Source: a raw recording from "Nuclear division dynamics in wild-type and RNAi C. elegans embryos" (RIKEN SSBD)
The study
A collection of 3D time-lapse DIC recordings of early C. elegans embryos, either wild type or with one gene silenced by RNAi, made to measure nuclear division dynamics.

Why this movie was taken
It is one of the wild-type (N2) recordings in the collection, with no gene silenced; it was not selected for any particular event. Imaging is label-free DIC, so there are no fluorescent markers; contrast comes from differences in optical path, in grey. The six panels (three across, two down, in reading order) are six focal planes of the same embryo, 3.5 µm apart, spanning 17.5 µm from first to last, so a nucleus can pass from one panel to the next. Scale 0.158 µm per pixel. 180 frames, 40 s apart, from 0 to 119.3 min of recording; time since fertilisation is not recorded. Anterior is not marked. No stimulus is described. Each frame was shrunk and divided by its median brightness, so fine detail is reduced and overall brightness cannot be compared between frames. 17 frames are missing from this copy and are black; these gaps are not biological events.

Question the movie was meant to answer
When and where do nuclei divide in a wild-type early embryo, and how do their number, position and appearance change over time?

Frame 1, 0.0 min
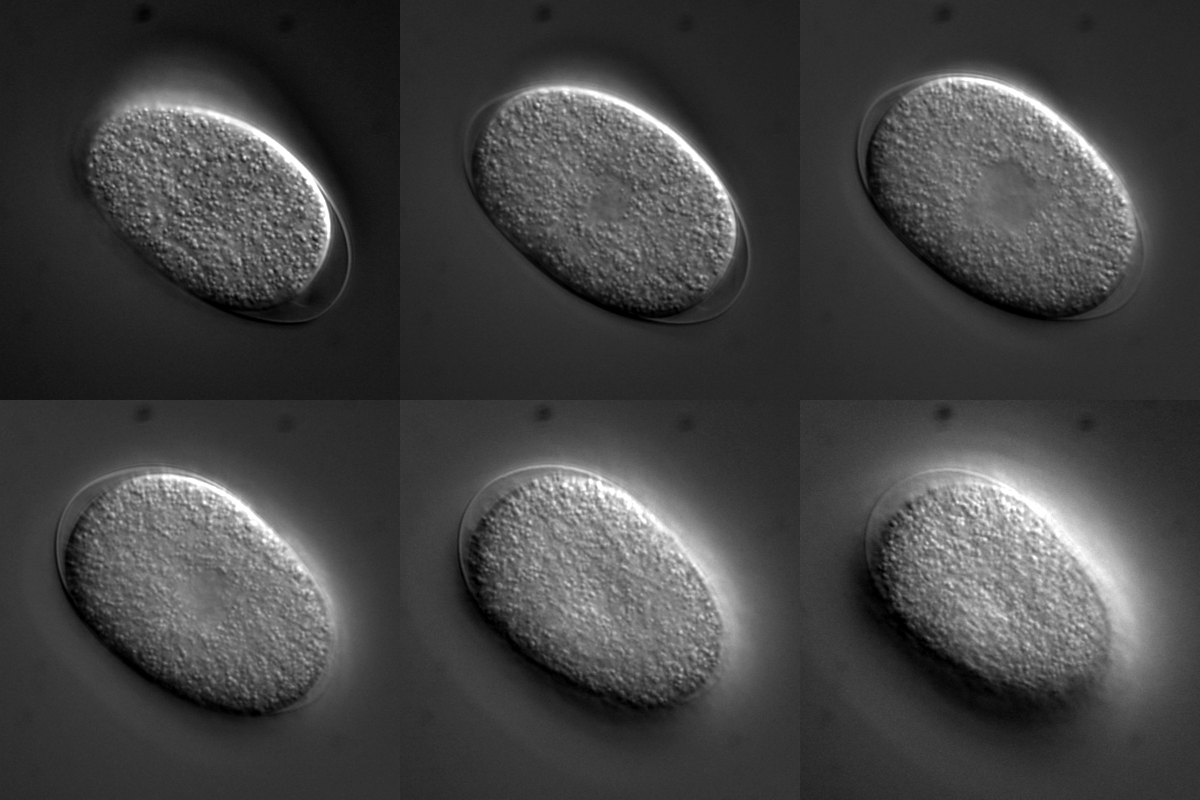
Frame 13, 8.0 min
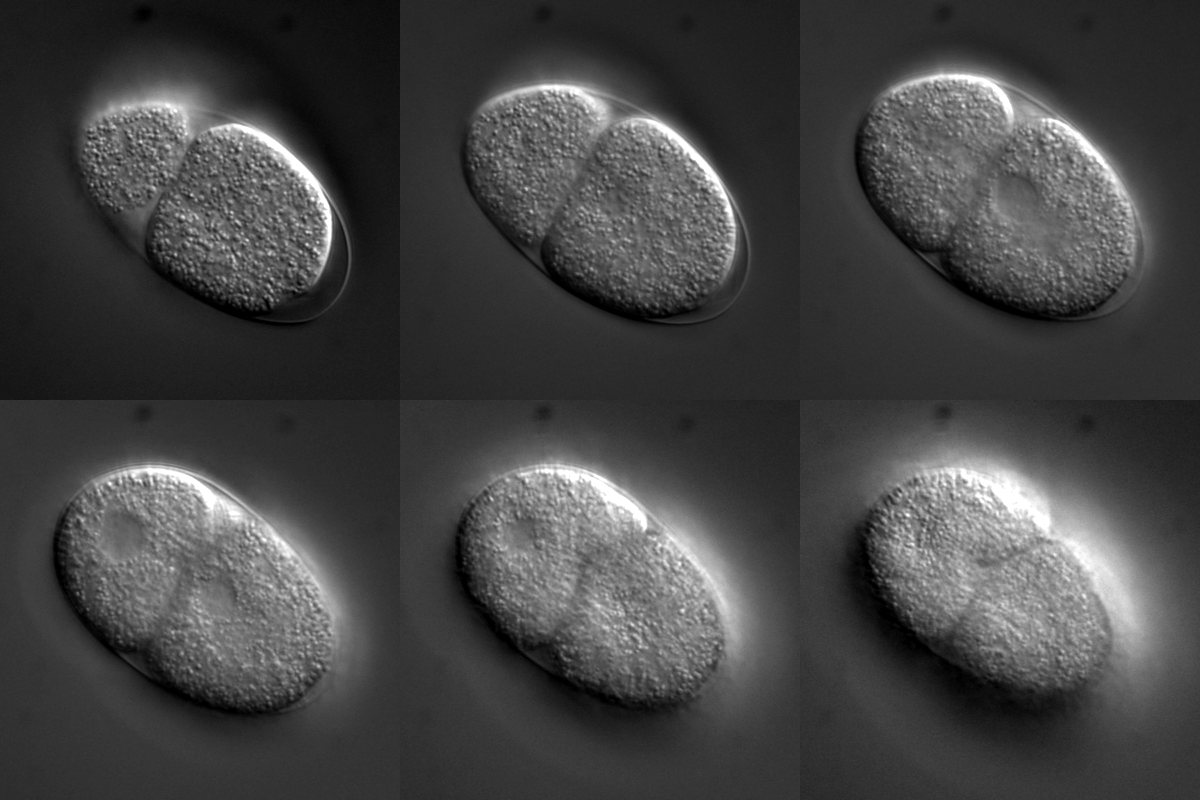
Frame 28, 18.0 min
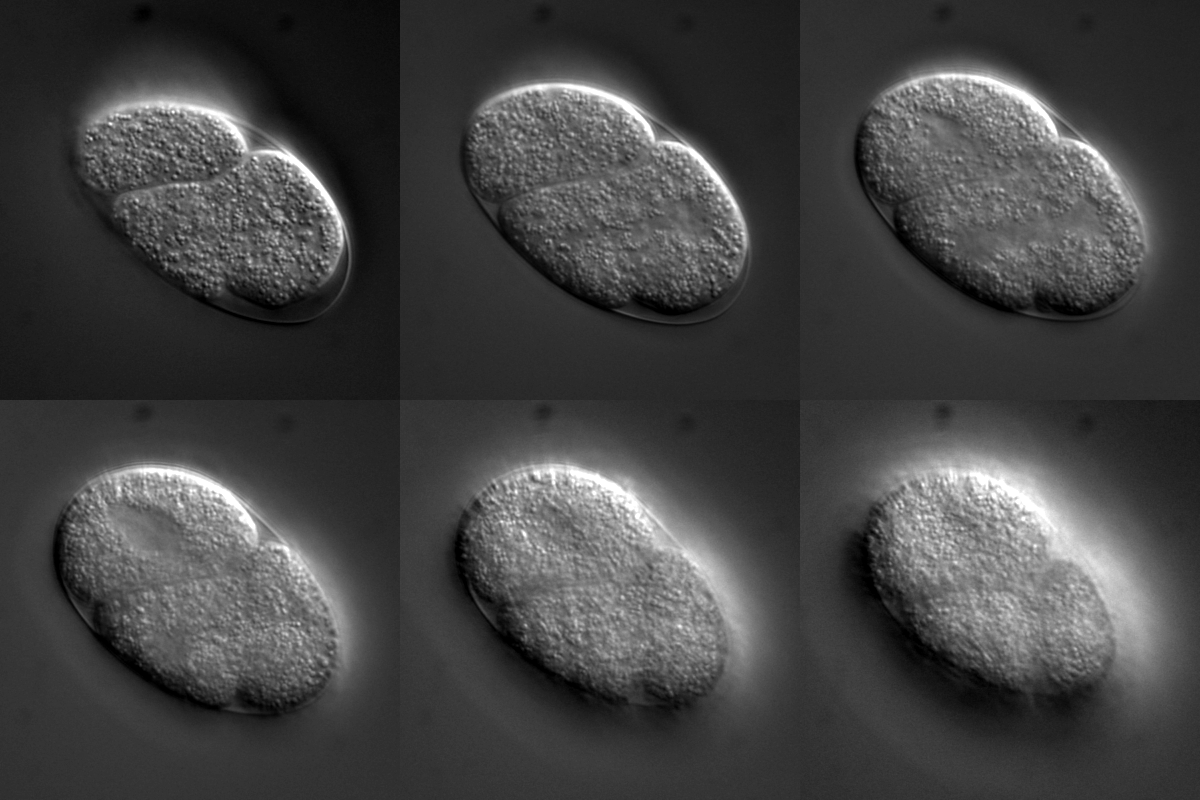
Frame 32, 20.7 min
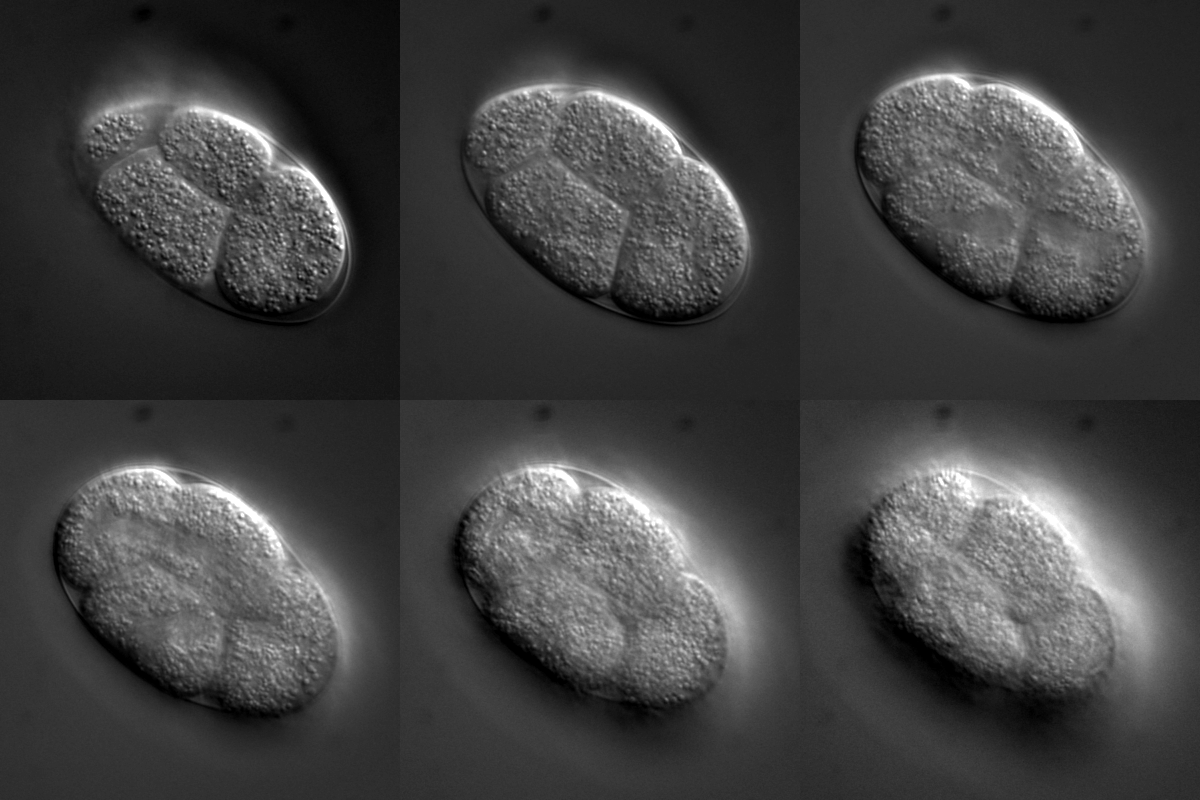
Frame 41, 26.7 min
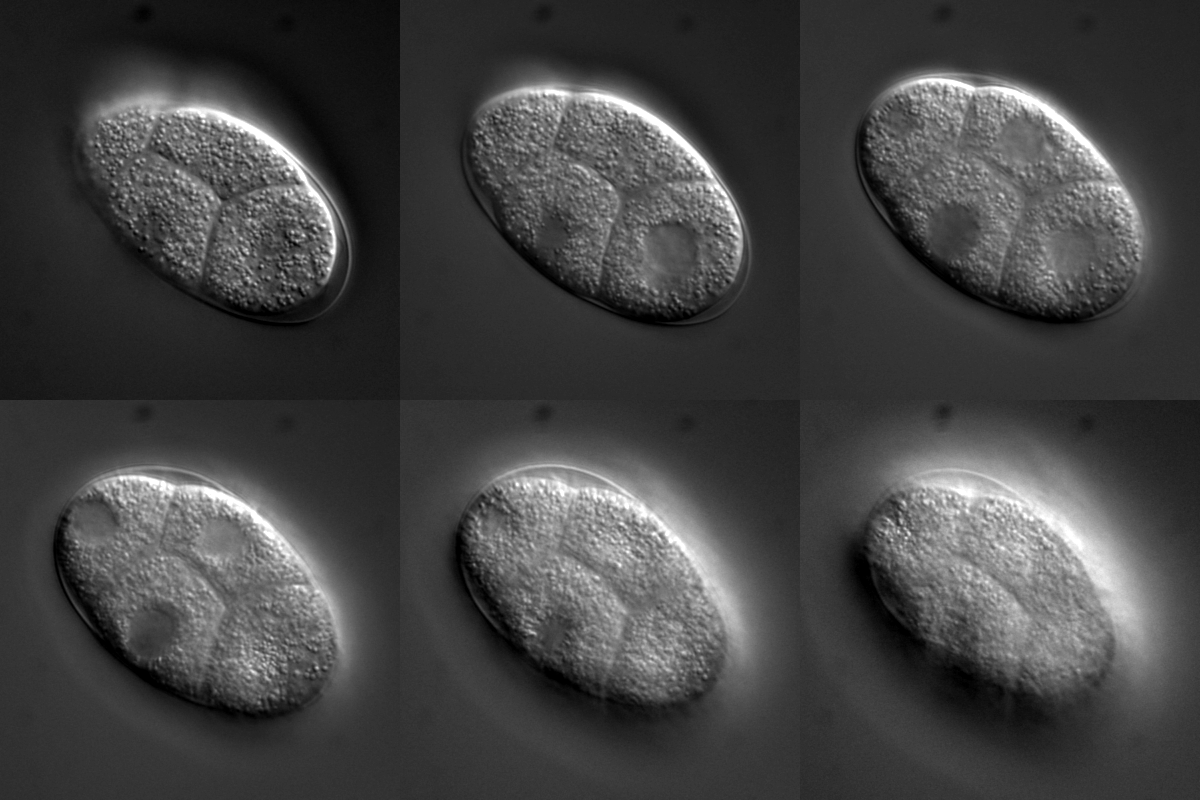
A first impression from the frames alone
The side where the first furrow leads becomes the EMS (ventral) side. Seen: the first furrow indents more deeply on one flank at about 3-4 min, and that flank keeps the deeper AB-P1 notch through 16.7 min. When AB skews, its posterior daughter slides along the opposite flank, so EMS forms on the notched side. Inference: the lopsided first cleavage may already bias the dorsal-ventral choice. Established: one-sided furrow ingression is common in this zygote, and earlier work has linked off-centre placement of the first midbody to dorsal-ventral axis formation. This is one embryo with two possible sides, so chance is a strong alternative.

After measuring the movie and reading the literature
First furrow side does not reliably predict belly
In this worm embryo the first division cuts in deeper on the side that later becomes the belly side, but in five other embryos the match was two yes, two no and one unclear, which is no better than chance.

The predictive claim failed its first test: of five other embryos, two agree, two disagree and one is unclear. The proper test, a blind 3D score over many wild types, could not be run.

The zygote of C. elegans often divides with a lopsided furrow. At four cells, the side on which EMS lies defines ventral. The first reader saw the two coincide in one embryo and asked whether one predicts the other.

In the main movie the coincidence is there. The lower-right cell has the larger nucleus and divides first, so it is AB. In plane 3 the upper-right notch is about twice as deep as the lower-left at frame 7 (about 19 against 9 px, 3.0 against 1.4 µm) and still at frame 25. ABp moves along the lower-left flank and EMS forms on the upper right. Against this, plane 2 is even at frame 8, and an automated septum measure favours the other flank in planes 3-4 at frames 7-9.

Among the other embryos, wild types 030212_03 and 030214_04 agree, but both miss frames near furrow onset and neither agrees in every plane. Wild type 070111_02 changes leading flank with plane and time. The tbx-33 and C35D10.13 RNAi embryos disagree at onset, weakly, with planes mixed in a check. Independent wild types alone are two of two scorable, p = 0.25. A lasting deeper notch is not a marker either: in 030212_03 it sits opposite EMS.

The mechanism is untested here and has a geometric difficulty (inference). A leading furrow carries the closing ring toward the lagging side, yet EMS is reported always to inherit the first midbody (PMC6983721). The midbody would begin on the wrong side and have to be moved. Compression induces rotational flow and an off-centre midbody, and such rotation prevents following the leading and lagging edges, so a flank need not stay the same flank.

Coarse plane spacing, 40 s sampling, missing frames and one-sided DIC shading could make a flank look ahead, above all when the true leading arc points along z.

One-sided furrowing is well documented. The record says nothing about furrow side or axis. The nearest paper opened is PMC6983721; Singh and Pohl 2014 could not be opened. Verdict: a modest asymmetry seen in one embryo; the prediction is unsupported, and a weak wild-type bias is not excluded.

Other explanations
1. Real but weak wild-type association (about 10%). For: 2 of 2 independent scorable wild types agree. Against: one wild type unclear, both RNAi embryos disagree at onset. The RNAi embryos are not proper negative controls.
2. A common cue such as free space in the shell, slide compression or tilt (about 10%). For: compression induces rotational flow and asymmetric midbody placement (PMC6803361); mechanical restriction gives asymmetric ring closure (PMC10709429). Shell clearance and rotation were not measured, so this is untested.
3. Direct bias through the first midbody (included in 1). Against: a leading furrow moves the closing point toward the LAGGING flank, yet EMS always inherits the P0 midbody (PMC6983721), so extra displacement would be needed. Inference; the midbody was not tracked.
4. Sampling and shading. Six planes 3.5 µm apart, a 40 s interval, missing frames and one-sided DIC shading could by themselves make one flank look ahead, especially when the true leading arc points along z. This plausibly explains plane disagreements and cannot be excluded as the source of the size of the lead; a two-fold outline difference in plane 3 persisting f7-f25 makes it unlikely as the whole cause in the main movie. No projection or averaging is involved in this copy, but it was shrunk.

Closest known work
Nearest opened: PMC6983721 (passages). Same: one-sided furrow in the first division (asymmetry parameter 1.7), P0 midbody always inherited by EMS, midbody remnant cited as a dorsoventral cue. Differs: no correlation of P0 leading side with EMS side in the passages read. What would be left as new is only that correlation, which these data do not support.
PMC6803361 (opened). Same: asymmetric midbody placement in compressed zygotes, attributed to rotational flow. Differs: no EMS-side score in the passages read.
PMC10709429 (opened). Same: asymmetric ring closure in the zygote; warns that compression rotates the cell so edges cannot be followed. Differs: mechanosensation, not axis.
PMC12013513 (opened). Same: leading and lagging edge. Differs: anillin mechanism; cues choosing the leading edge called incompletely understood.
PMC11194556 (opened). AB spindle alignment and a late rotation of the AB cell; no P0 furrow link in the passages read.
Singh and Pohl 2014 (Dev Cell; rotational flow, asymmetric midbody positioning, dorsoventral axis) is closest by title. Seen only as a citation; a search by title did not return it. NOT read; it may already contain this comparison.

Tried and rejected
- Needed tests not done: a blind 3D score over many wild types (only 4 wild types listed, all used), shell clearance, midbody tracking, cortical rotation.
- Texture segmentation with convex-hull notch depth: followed the eggshell, discarded.
- Automated septum-ridge depth: finds clear septa (wt_030212_03 f9) but misses shallow notches and varies between planes; used as support, and where it contradicts the eye reading that is reported.
- Anterior at upper left in the main movie: rejected, since the lower-right cell divides first and is AB.
- klp-19 and mdt-30 RNAi movies not examined. An 'other8' folder was on disk, but I had not opened it and had used the five allowed, so I left it alone.
- Scoring was not blind to outcome.

